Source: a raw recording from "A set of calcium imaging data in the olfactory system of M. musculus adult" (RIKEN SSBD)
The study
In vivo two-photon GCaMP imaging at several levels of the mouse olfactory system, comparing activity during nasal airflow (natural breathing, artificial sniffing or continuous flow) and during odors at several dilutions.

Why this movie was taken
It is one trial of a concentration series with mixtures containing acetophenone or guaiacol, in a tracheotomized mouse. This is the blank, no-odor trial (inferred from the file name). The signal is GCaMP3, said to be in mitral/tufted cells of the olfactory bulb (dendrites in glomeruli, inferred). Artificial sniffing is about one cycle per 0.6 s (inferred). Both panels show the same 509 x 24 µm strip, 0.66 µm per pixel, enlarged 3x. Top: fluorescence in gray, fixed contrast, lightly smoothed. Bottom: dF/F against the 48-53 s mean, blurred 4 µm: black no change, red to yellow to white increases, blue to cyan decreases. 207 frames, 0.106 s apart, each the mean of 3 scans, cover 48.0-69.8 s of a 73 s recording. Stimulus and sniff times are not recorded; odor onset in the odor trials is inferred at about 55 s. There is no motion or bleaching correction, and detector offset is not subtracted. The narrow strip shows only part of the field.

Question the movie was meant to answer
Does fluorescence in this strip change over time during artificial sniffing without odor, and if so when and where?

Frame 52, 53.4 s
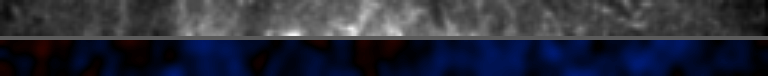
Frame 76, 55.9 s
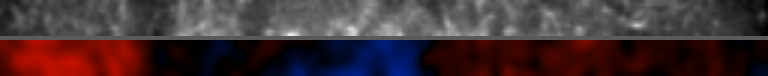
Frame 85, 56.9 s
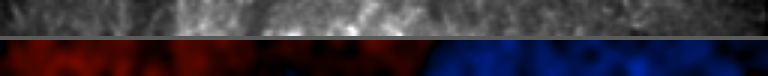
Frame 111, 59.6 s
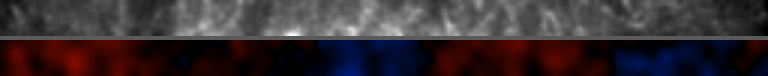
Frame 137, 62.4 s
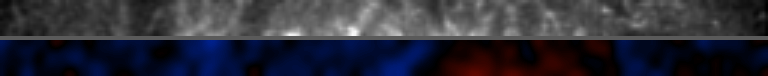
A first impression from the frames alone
One glomerulus gives a roughly 6 s sniff-paced response in a no-odor trial. Seen: tufts that barely followed the sniff rise abruptly as a block at about 55.8 s, peak near 18% at 56.6 s, wane one sniff at a time and reach rest by about 61.7 s, with no clear repeat. The sniff rhythm in this block is strong only while its mean level is raised. Known: GCaMP3 decay is too fast for a single burst to last 6 s. Inference: sensory input was renewed on successive sniffs, from residual odor, solvent or a flow change at the valve; sub-threshold sniff input made visible by added depolarization would also give rhythm only during the response. A selective response in a blank affects how weak dilution responses of this glomerulus should be read.

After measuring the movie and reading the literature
A "blank" trial evokes an odor-like glomerulus response
In the one trial labelled as no odor, one patch of the mouse smell center lit up sniff by sniff during roughly the same six seconds when odor is given in the other trials, which suggests, without proving it, that the blank carried a trace of some smell.

This is one event in one blank trial. The tests that would prove its cause (a repeat blank, a valve-silent trial, flow or odor records, trial order) do not exist in the available data.

What is seen is solid. A near-end block of mitral/tufted dendrites, quiet for seven seconds, rises abruptly at 55.8 s, peaks at 17% in the color panel, carries a clear sniff rhythm, declines over about ten sniffs and is at rest by 61.8 s. Movement, saturation and repeated frames do not explain it. Averaging three scans could not create it. The narrow strip means that 'one glomerulus' is inferred.

The timing is the main clue. In 4 of 4 odor movies this block starts at 55.1-55.4 s and falls at 61.3-61.65 s. The blank event begins about one sniff later and halves slightly earlier, at 61.12 s, but a decay with an off-step at 61.5 s fits better than decay alone. There are 0 comparable events in about 40 s of quiet time, too little to exclude a chance burst.

The response is not fully selective. Both right blocks show one large sniff at 55.30 s, the second block rises for about four sniffs, and the far-right block is suppressed. A sustained flow change is unlikely because the middle block keeps its sniff amplitude and phase.

The input does not resemble acetophenone: the sniff lag is about 219° in the blank and about 340° in both acetophenone trials, and the pattern inside the block is unlike. It looks more like guaiacol (lags of 218-222°; pattern correlation 0.34-0.59 in all five column ranges). But the blank's lag is also close to the block's resting lag of 245°, and another block drifted as far. Two glomeruli that answer guaiacol 1:900 have no sustained response, and the far-right block moves the wrong way. The substance is therefore unidentified.

I put about 70% on a weak chemical stimulus from line, vial or solvent. The reader's idea of renewed sensory input is supported; the choice among residual odor, solvent and flow is narrowed, not settled; selectivity is overstated.

Contaminated blanks are a recognized hazard: PMC5890244 interleaves clean-air trials to detect them. What is left as new is this single documented example. The likely source paper could not be opened. Practically, this blank is a poor zero baseline for weak responses of this glomerulus.

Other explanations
Flow or pressure change at the valve as the sustained cause: about 14%. For: large sniff at 55.30 s in both right blocks; near-resting phase of the near block; step in the far-right block near 61.2 s. Against: b3, a strongly sniff-locked block, keeps amplitude (0.115, 0.109, 0.106) and phase (14°, 15°, 18°); the near block follows the resting sniff least. The far-right transient has an equal before stimulation in trial 40.

Spontaneous burst or state change: about 8%. For: one trial; b4 and b5 dip spontaneously at 53-54.7 s. Against: both ends lie near the stimulus window; 0 comparable events in about 40 s, an exposure too short to exclude it.

Carryover of acetophenone mixture from trial 38: about 6%. For: adjacent file number; far-right suppression is acetophenone-like. Against: phase and spatial pattern differ; gap1, b2 and b4, driven strongly at 1:8100, show no comparable response. Phase at still lower dose is unmeasured.

Depolarization revealing constant sub-threshold sniff input (the reader's alternative): a mechanism, not separately testable; it may act under any cause. The 3-fold rhythm increase near the resting phase fits it.

Motion, focus, bleaching or display artefact: under 2%.

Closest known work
Nearest: PMC5890244 (passages opened). Same - clean-air trials were interleaved with concentrations 'to identify potential contamination', and only one odorant was tested per day in imaging, so contaminated blanks are a recognized hazard. Differs - no contaminated-blank response in the passages read. Left as new: one example in one mouse, with within-block pattern and sniff lag compared with four odor trials.

PMC9352350 (passages opened): same - artificial inhalation, empty and solvent controls, washing against inter-trial contamination, most odorants effective at picomolar-nanomolar concentration. Differs - sensory-neuron input; no such blank event in the passages read.

PMC7378796 (passages opened): same - sniff-locked output neurons without odor. Differs - ongoing locking, not a 6 s episode.

PMC13116878 (passages opened): same - airflow and, weakly, ambient odor set glomerular baseline. Differs - steady state, awake mice.

PMC11908152 (passages opened): valve-gated delivery with imaging of mitral/tufted glomeruli; nothing on contaminated blanks in the passages read.

Iwata et al. 2017: not available, not used as a test.

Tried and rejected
Motion, by registering three regions: no shift. Repeated frames: none. Saturation: negligible. Bleed-through from the neighboring block: rejected, because phases differ by about 100° and gap1 stays low. Comparing gray dF/F across movies: rejected, since displayed baseline differs between files (0.140 vs 0.09-0.10); color was used, though its decoding above +30% is approximate. Wrong sniff frequency as the cause of the phase gap: rejected, since all movies' lags move together. Edge gradient as the cause of the spatial match: the guaiacol preference survives trimming columns but weakens (0.34-0.36 in columns 30-100). Raw dF correlations favor guaiacol less clearly (0.59-0.62 vs 0.36-0.50). The blank's phase as distinct from resting: withdrawn, because another block shifted equally. The far-right transient as proof of valve switching: withdrawn, because trial 40 has an equal one earlier.

